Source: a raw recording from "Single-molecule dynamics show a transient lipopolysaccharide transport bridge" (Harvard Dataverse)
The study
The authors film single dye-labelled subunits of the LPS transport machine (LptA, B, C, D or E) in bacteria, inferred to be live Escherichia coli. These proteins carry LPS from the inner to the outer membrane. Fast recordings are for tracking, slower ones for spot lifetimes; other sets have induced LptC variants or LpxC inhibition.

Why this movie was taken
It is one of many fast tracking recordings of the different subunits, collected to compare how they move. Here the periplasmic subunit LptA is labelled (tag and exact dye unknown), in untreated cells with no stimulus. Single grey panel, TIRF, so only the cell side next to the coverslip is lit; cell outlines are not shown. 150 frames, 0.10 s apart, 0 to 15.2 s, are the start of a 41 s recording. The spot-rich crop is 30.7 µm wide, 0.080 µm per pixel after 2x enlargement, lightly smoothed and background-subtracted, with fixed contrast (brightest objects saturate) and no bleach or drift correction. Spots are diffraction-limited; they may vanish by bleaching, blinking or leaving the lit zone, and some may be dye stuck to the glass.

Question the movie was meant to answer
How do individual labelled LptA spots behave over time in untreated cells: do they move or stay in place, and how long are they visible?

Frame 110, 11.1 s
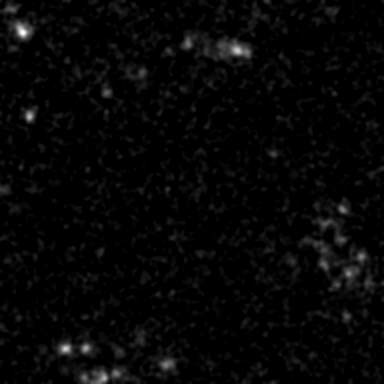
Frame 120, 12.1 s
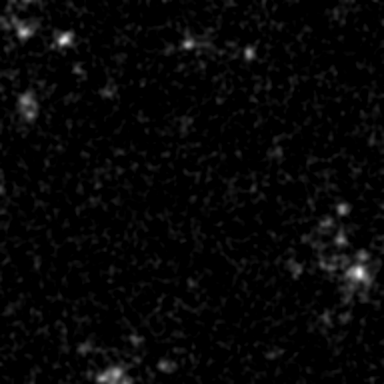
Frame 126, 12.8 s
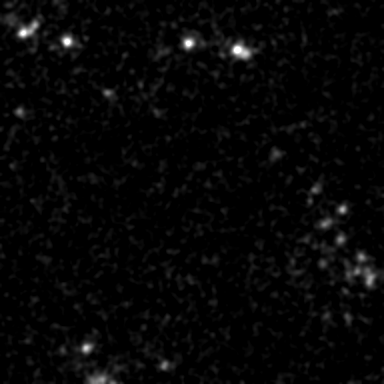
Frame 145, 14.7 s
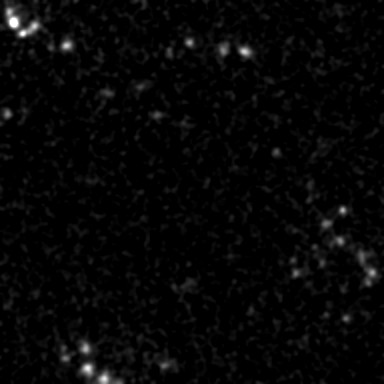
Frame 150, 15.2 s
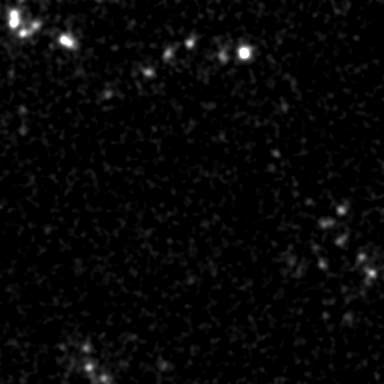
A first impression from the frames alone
Diffuse LptA fills the stretch beside two sites when their compact signals weaken or disappear. Seen: a diffuse band about 2 µm long overlaps the two sites at 11.1 s as the bright spot weakens. Both sites are bright and compact at 12.8-13.0 s. At 13.4 and 13.9 s neither shows a compact spot and a faint streak covers the same stretch, then a compact spot is back by 14.2-14.3 s. The left-hand neighbour stays visible throughout. Inference: bleaching or a dark dye should leave background, so a streak replacing the spots suggests LptA became mobile locally and was later held again. A separate mobile molecule becoming noticeable only when the bright spots are off is the main alternative.

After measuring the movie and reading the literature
Haze does not replace the vanished LptA spots
In one movie, two bright spots of the lipopolysaccharide-transport protein LptA dimmed together once for about a second, and most of their light was lost from view rather than spread into the nearby haze, which flickered 19 of 20 times while the spots were not both dim.

The tests that would settle this directly, fixed cells and raw unsmoothed intensities with a known dye, cannot be run here. The case also rests on two dim episodes, one of them a single frame.

The first reader saw two fixed LptA spots dim, saw haze in the same stretch, and proposed that LptA came loose, wandered nearby and was caught again: a direct view of a bridge protein letting go and rebinding. The pieces are visible, but not linked in the way that reading needs.

What is seen. Two sites about 0.9 µm apart are bright in frames 125-130, fall together at 131, and one is bright again at 140. Haze is real in frames 110 and 135-137. The left neighbour stays visible, though it dims too.

What is not seen. Haze does not occupy the dim period; in frames 131, 132, 138 and 139 it is below average. Of 20 haze episodes, one falls in dim frames and 19 do not. Strong bursts mark 1/10 dim and 17/126 bright frames. Light is not conserved: the spots lose about 30,000 units while the residual in the stretch and the non-compact light along the row do not rise. Had half the lost light become local haze, the zone should have gained about 3,300; it changed by -700 ± 1,300. A quarter is not excluded.

Measurements on the other side. Haze averages slightly more in frames 131-139 than in 122-130 (4,814 against 4,070), within block-to-block variation, and more again (6,728) once B is back. Site A's ring seemed brighter when A was off, but only because it includes B; masking B reverses the sign. The joint dimming has no demonstrated cause.

Other movies. In five more movies, 6 of 48 switching sites have a brighter surround when off, whereas an added half conversion makes 45 of 48 positive. A few single positive sites were not followed up.

Best account (inferred, about 80%). The spots switch in place for an unresolved reason, while other mobile LptA passes by and blurs within each 0.1 s exposure. The haze is noticed when the bright spots are dim. Fast release into the whole cell cannot be excluded, but would leave no local streak.

Processing. Smoothing, 8-bit scaling and clipping at zero (47% zeros) can hide very faint haze; they do not create the bursts, which far exceed empty patches. Choosing a few stills out of 150 frames could produce the apparent link. The nearest paper opened is PMC5147803; the source paper could not be opened.

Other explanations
Local release then recapture within the stretch (the first reader's reading): predicts haze anticorrelated with compact light and a conserved total. Measured correlation is +0.20 (all frames) and +0.11 (frames 105-150), and the total falls by about half. As the main cause, about 4%; a share of a quarter or less is not excluded.
Release with fast dispersal through the cell or out of the lit zone: fits the lost light, predicts no local streak, and cannot be told from blinking here. About 12% as main cause of the loss in frames 131-139.
Shared focus or illumination dip: the left neighbour also dims, 258 to 159, but its width does not grow (3.71 to 3.61 px), and other fixed sites (361,256), (163,366), (339,240) and (22,32) change by about 10% or less. About 3%.
One molecule moving between A and B: in frames 111-124 A and B trade brightness, and frames 118-119 fit one intermediate blob better than two spots (cost ratios 0.64, 0.57), but A and B are not anticorrelated overall (rho -0.09, p = 0.57). Possible for single events; does not explain both being dim. About 1% as main cause.

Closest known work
PMC5147803: nearest paper opened, passages read. Same: single labelled E. coli envelope proteins (FepA, TonB) imaged in live cells, with confined motion, blinking or one-step bleaching used to choose single molecules, and finite-exposure effects modelled. Different: other proteins, no spot-to-haze conversion. Nothing is left as new here once the linkage fails.
PMC10842706: source paper, could not be opened; by its title it concerns transient Lpt bridges, the idea behind the release reading.
PMC13742822: opened, only 1,786 characters available; from the search summary, cryo-EM of P. aeruginosa LptB2FGC-LptH. Same machine, no live imaging.
PMC8727689, PMC7237710: search summaries only; Lpt complex stability and LptC-LptA interaction.
PMC13167466: search summary only; spontaneously blinking dyes, general precedent only since the dye here is unknown.

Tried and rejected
A kymograph at the wrong rows (y 62-88) was discarded. Narrower haze zones, to cut spot-wing leakage: correlation stays positive, +0.26 to +0.15; the farthest zone (x<222) gives 3,268 dim against 3,692 bright, 3,349 late bright. Removing the leakage by regression gives dim minus bright of -127 (all) and -374 (late). East-side zone: 401 dim, 834 bright. Duplicate frames and large drift ruled out. Frames 1-10 left out of the on/off test because of saturation. Apparent positive ring at site A traced to neighbour B. Two-site exchange not supported overall. Tests that cannot be run: fixed cells, unsmoothed raw data, dye-step analysis with a known dye.

